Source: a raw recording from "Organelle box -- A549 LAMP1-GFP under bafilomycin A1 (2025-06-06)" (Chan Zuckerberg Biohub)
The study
Live A549 human lung adenocarcinoma cells, endogenously GFP-tagged at LAMP1 (a lysosome marker), were given bafilomycin A1 (5 or 50 nM), which blocks lysosomal acidification, or the vehicle DMSO. Imaging began about 3 h or 20 h after treatment, with nine fields per condition.

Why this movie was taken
It is one field of well 05, one of many recorded so that doses and treatment times can be compared with vehicle. Cells are uninfected and got 5 nM bafilomycin A1 3 h before the first frame. Top left: LAMP1-GFP. Top right: brightfield, one plane. Bottom left: nuclear stain. Bottom right: merge, GFP green and nuclei magenta. There are only 4 frames, at 3, 4.65, 5.65 and 6.65 h after treatment, so cells can move, divide or detach unseen between them. Spinning-disk confocal, 0.349 µm per pixel. GFP is a maximum projection that may not span the cells' whole depth. Fluorescence is reduced in size and shown at fixed contrast with gamma 0.7; the brightest parts can saturate. Bleaching, drift and focus are uncorrected. There is no pre-treatment frame. The field was not chosen for what it shows and may be uneventful.

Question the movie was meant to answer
Do the brightness, size, number or position of LAMP1-GFP structures, or the cells themselves, change between 3 and 6.65 h of 5 nM bafilomycin A1, and if so how?

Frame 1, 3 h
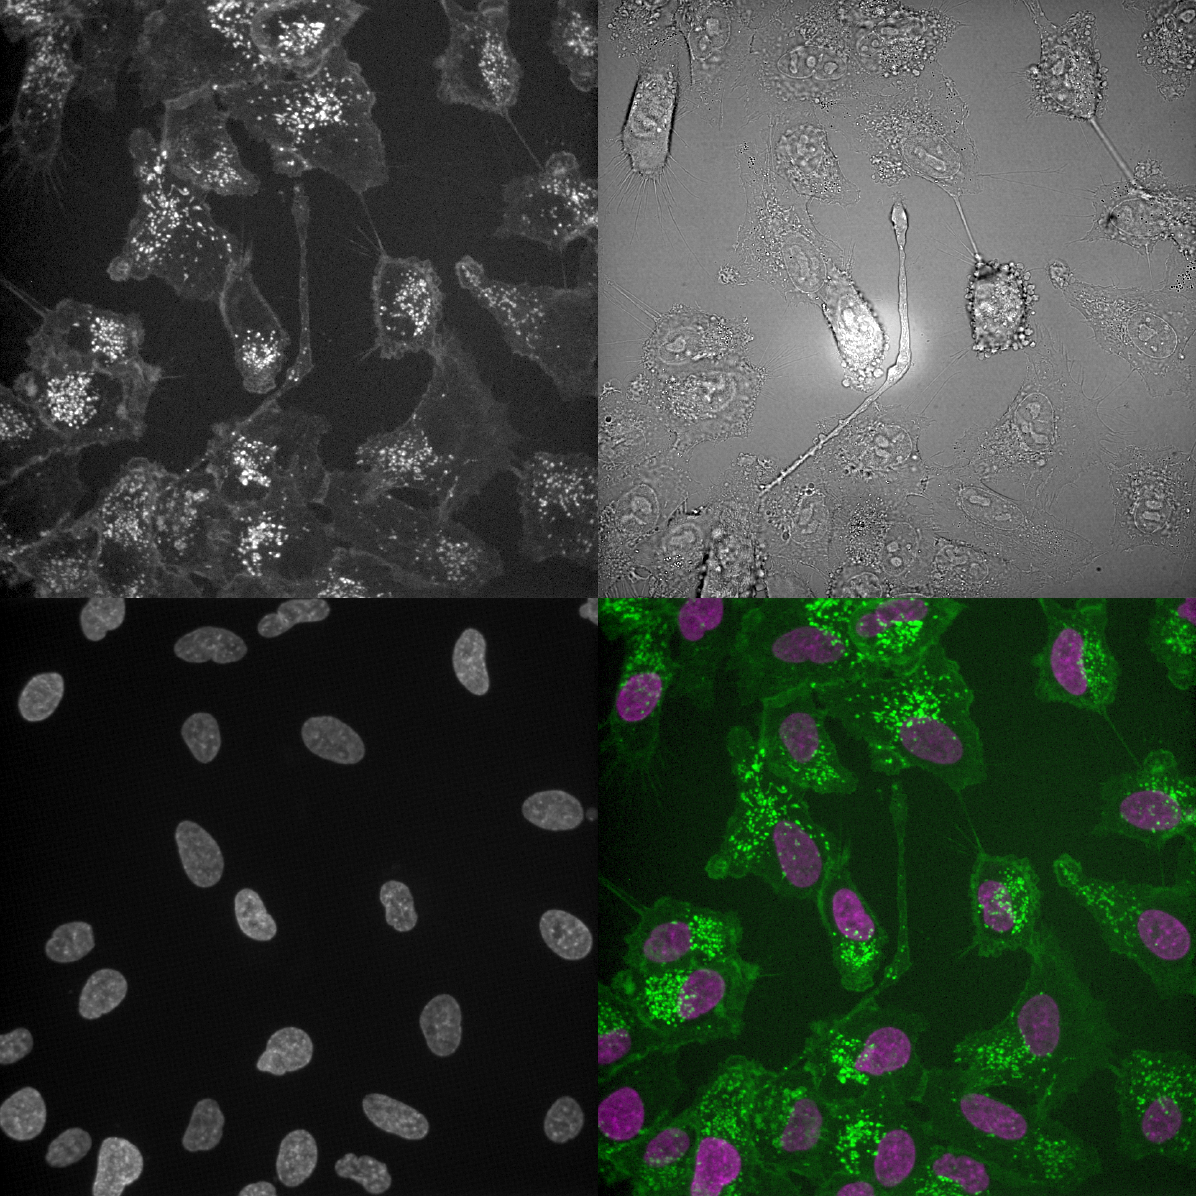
These A549 lung carcinoma cells carry GFP on their own LAMP1, a heavily glycosylated protein of the late endosome and lysosome membrane, so each bright spot is probably one such organelle or a tight cluster. Normally the V-ATPase pumps protons into these compartments, keeping hydrolases active and allowing endocytic and autophagic cargo to be degraded. Bafilomycin A1 blocks that pump; in other cells, undegraded material then builds up and lysosomes can swell or shift position. LAMP1-GFP reports membrane, not pH, so the movie can show only those downstream effects.

Three hours into 5 nM drug, most cells remain attached and spread. Their nuclei are in interphase, none mitotic or clearly fragmented, though several are indented and an upper cell's is pinched into two lobes. Lysosomes are numerous and mostly discrete, crowded on one side of the nucleus, probably around the microtubule-organizing centre, while several cells also scatter them outward. Faint LAMP1 at cell edges probably reflects the pool that reaches the plasma membrane. A few cells look contracted and knobbly at the margin, and a long, nucleus-free process, poor in lysosomes, spans the central gap. No grossly swollen vacuoles dominate. Vehicle cells at this time have similar discrete, one-sided lysosomes and some knobbly margins, so neither feature points to the drug; this is the baseline for what follows.

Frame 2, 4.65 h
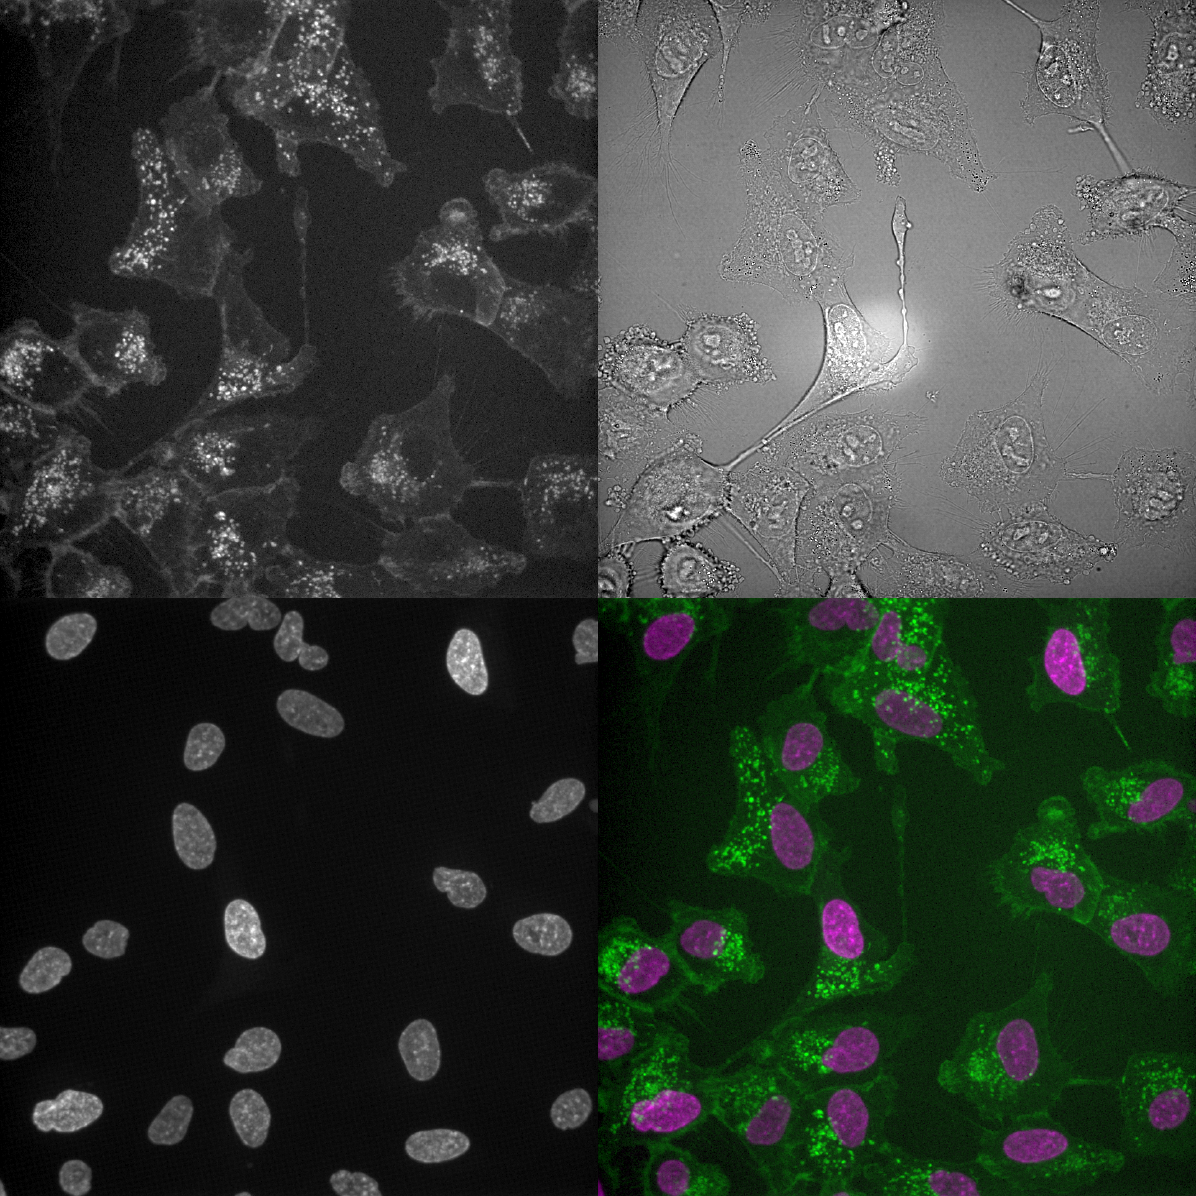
These cells are still crawling and changing shape, which argues against general collapse by 4.65 h. The contracted, knobbly cell right of the central gap has probably respread and met its neighbour, while the pair at the left margin has drawn in and become more knobbly. Contraction is therefore coming and going cell by cell, as adhesion and actomyosin tension would produce. The long process has thinned and beaded along its shaft but keeps its bulbous tip. Beside the gap, another cell has spread down to its base; the cell's lysosomes, already at that end at 3 h, stay there as the body extends.

Lysosomes remain discrete and mostly on one side of the nucleus, without obvious swelling. In the large upper cell some now reach a far corner that was nearly empty, perhaps carried along microtubules or spread as the cell reshapes; the neighbour with the two-lobed nucleus has also moved against it, so part of the apparent dispersal is probably that cell's own lysosomes. A taut strand joining two upper-right cells now carries LAMP1 along part of its length.

LAMP1 spots dim in many cells, but they dim similarly under vehicle, as bleaching would produce, so this is not evidence of lysosome loss. Some nuclei stain more brightly, as in vehicle, perhaps from dye uptake, without mitosis or clear fragmentation.

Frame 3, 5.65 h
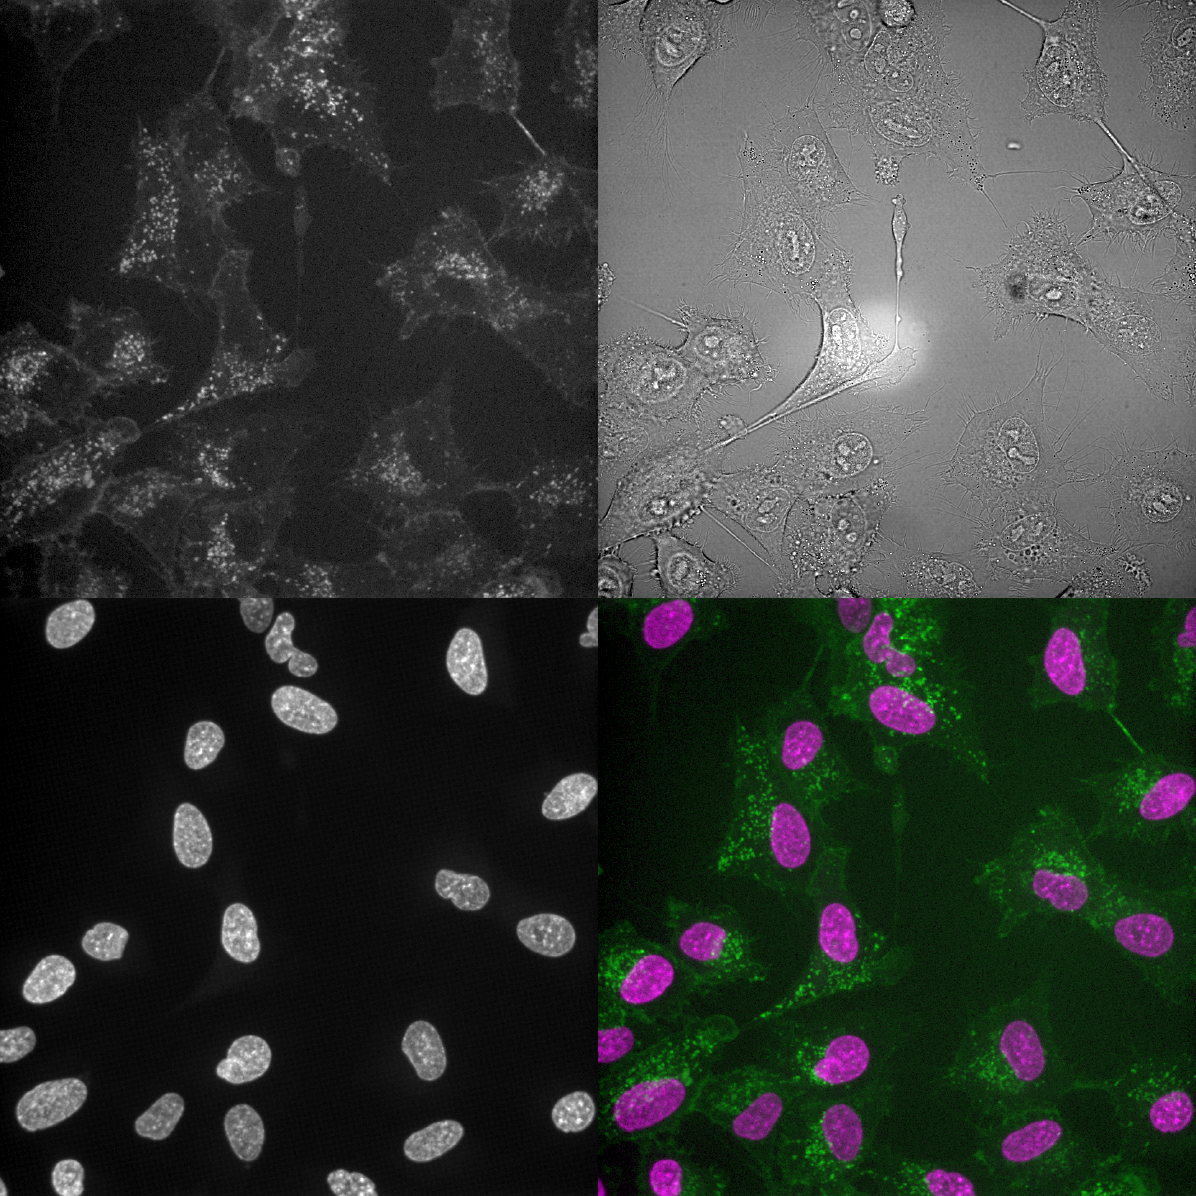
The cells are mostly respreading. The knobbly pair at the left margin, the upper-right cell and the one at lower right have lost much of their beaded edge and now show flatter margins with fine spikes, probably filopodia or retraction fibres. Contraction here is therefore reversible, and vehicle cells also become spiky by this time, so the switch need not be the drug's doing. Beneath the large upper cell, a bleb-covered lobe has rounded into a knob near the tip of the long process.

Lysosomes follow some of these shape changes. Beside the gap, they now string down the cell's narrowing tail, which holds about 40% of its LAMP1 spot signal against almost none an hour earlier; in the large lower-left cell they lie along its length, probably on microtubules. The strand joining two upper-right cells has become a bright LAMP1 line about 15 µm long, while LAMP1 fades elsewhere. Lysosomes or LAMP1-bearing tubules have probably moved into it, though its settling into the imaged depth could add to this; nothing shows them crossing between cells. Most other cells keep a one-sided cluster, without obvious swelling.

One lower-right cell now holds a group of small round vacuoles beside its nucleus, and its upper neighbour has a few smaller ones.

Spots and cell edges otherwise dim further, as in vehicle, which suits bleaching better than selective lysosome loss. Nearly all nuclei brighten while mostly keeping their shapes, also as in vehicle, probably from continuing dye uptake rather than chromatin condensation; none is mitotic or clearly fragmented.

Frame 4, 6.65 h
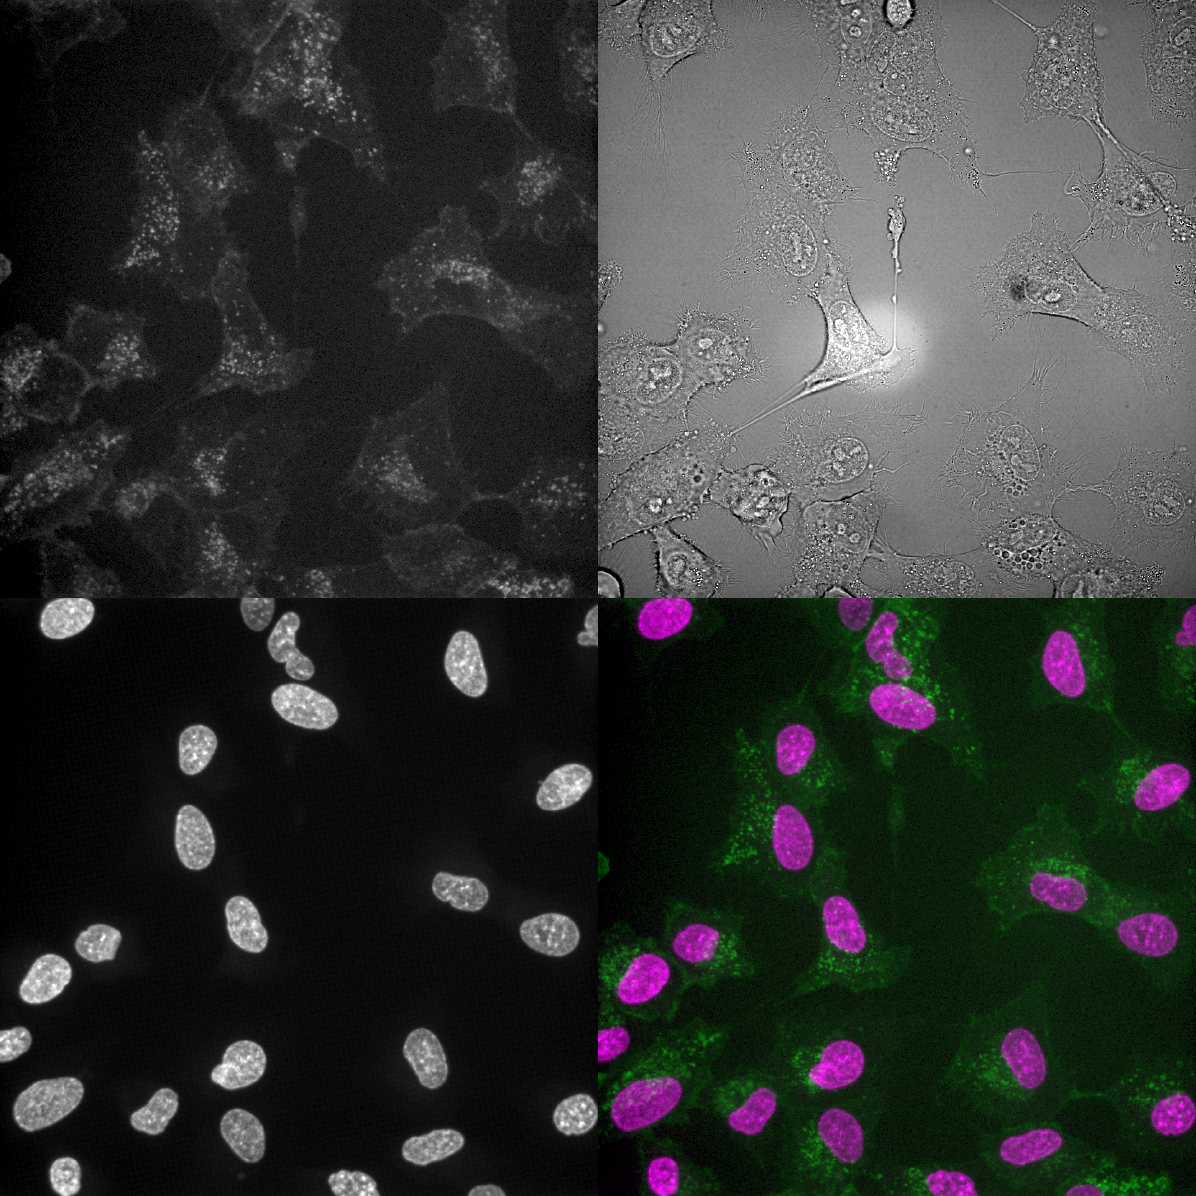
Some cells have become vacuolated. Near the lower right, the cell that held small vacuoles at 5.65 h is now packed with round ones up to about 2 µm across, and in its upper neighbour the few small ones beside the nucleus have become a clear cluster. These are probably swollen endosomes or macropinosomes, from disturbed ion balance or membrane traffic. A vehicle cell in another field is also full of vacuoles at this time, so they do not require bafilomycin; stress from culture or imaging is at least as likely, though the drug could still add to it. They lack clear LAMP1 rims, but with LAMP1 now so dim a faint rim could be missed, so I can't call them lysosomes or exclude it.

Other cells keep reshaping. Beside the gap, the cell's lysosomes have withdrawn from its tail, their mean distance from the nuclear centre falling from about 20 to 13 µm, and leave a thin strand behind. The bright LAMP1 line between the two upper-right cells has faded to a faint thread as the lower cell spreads up to meet its partner. The upper cell's knob now joins an arched edge, while a lower-left cell has contracted and become rough, with an indented nucleus and its lysosomes packed into one compact cluster.

Elsewhere, LAMP1 spots remain discrete, mostly one-sided and no larger. They are dimmer again, as in vehicle, probably from bleaching. Nuclei remain intact and non-mitotic, so vacuolation has not brought visible death.

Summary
Lysosomes use the V-ATPase to acidify their lumen and degrade cargo, while motors on microtubules set their position. LAMP1-GFP marks their membrane, not their pH. At 3 h of 5 nM bafilomycin, most cells were spread, with many discrete LAMP1 spots, mostly on one side of the nucleus. By 4.65 h some contracted cells had probably respread while others drew in, and by 5.65 h several knobbly margins had become flatter and spiky. Adhesion and actomyosin tension probably drove this reversible remodelling. Lysosomes often followed it: beside the central gap they stayed at the end facing the long process from 3 to 4.65 h, strung along the tail at 5.65 h, and drew back toward the nucleus by 6.65 h. LAMP1 also entered a strand joining two upper-right cells at 4.65 h, peaked there at 5.65 h and had faded by 6.65 h. Small vacuoles appeared in two lower-right cells by 5.65 h and were larger and more numerous at 6.65 h. A lower-left cell contracted and its nucleus became indented. No mitosis or clear death was visible.

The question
Partly. LAMP1 spots and cell edges dim steadily, the brightest spots to a little over a third of their 3 h contrast, but in two vehicle fields they fall to about two fifths, so most of this is probably bleaching. Spot diameter stays near 1.5 µm, as in vehicle, close to what the image can resolve. Absolute number cannot be judged, because dim spots fall below visibility and crowded ones merge. Position changes in individual cells, notably beside the gap, without a shared move inward or outward: the median spot stays 4 to 5 µm from a nuclear edge. The cells change shape throughout, and two become clearly vacuolated. Vehicle cells also switch from knobbly to spiky margins, brighten their nuclei and, in one case, vacuolate, so none of these changes can be assigned to 5 nM bafilomycin. In one 50 nM field many cells rounded by 6.65 h, with LAMP1 drawn in; this field shows no such collapse. These are few fields and wells, and changes made before 3 h could be missed.

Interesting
First, the vacuoles lack clear LAMP1 rims. They may be macropinosomes or swollen endosomes. Bafilomycin prevents the vacuoles that PIKfyve inhibition causes [PMC6150535], yet vacuoles after hypotonic stress were reported to form despite it [PMC11599563], and one vehicle cell here vacuolated too. Vacuolation is clear; identity and cause are uncertain. Fluorescent dextran, EEA1 and a pH probe, with less-illuminated vehicle and drug wells, would test this.

Second, the strand between two upper-right cells fills with LAMP1 while other signals fade. In prostate cancer cells, lysosomes move between cells along such bridges [PMC11762852]; here it could equally be organelles entering a stretched tail, or the strand settling into the imaged depth. Its brightening is clear, transfer is not. Imaging every few seconds with one cell's lysosomes labelled would tell.

Third, the long nucleus-free process thins and becomes beaded while its bulbous tip persists. It could be a retraction tail or a remnant left by a migrating cell. Thinning is clear, origin unknown. Frequent imaging from before treatment, with membrane and microtubule labels, would show whether it remains connected.

Fourth, an upper cell's nucleus appears as two lobes joined by a narrow waist throughout, from 3 to 6.65 h, even as the cell moves. This could reflect an earlier faulty division or lasting mechanical constriction; overlapping nuclei are less likely but possible. I am moderately sure of the shape. Lamin staining in three dimensions and lineage tracking would distinguish these.

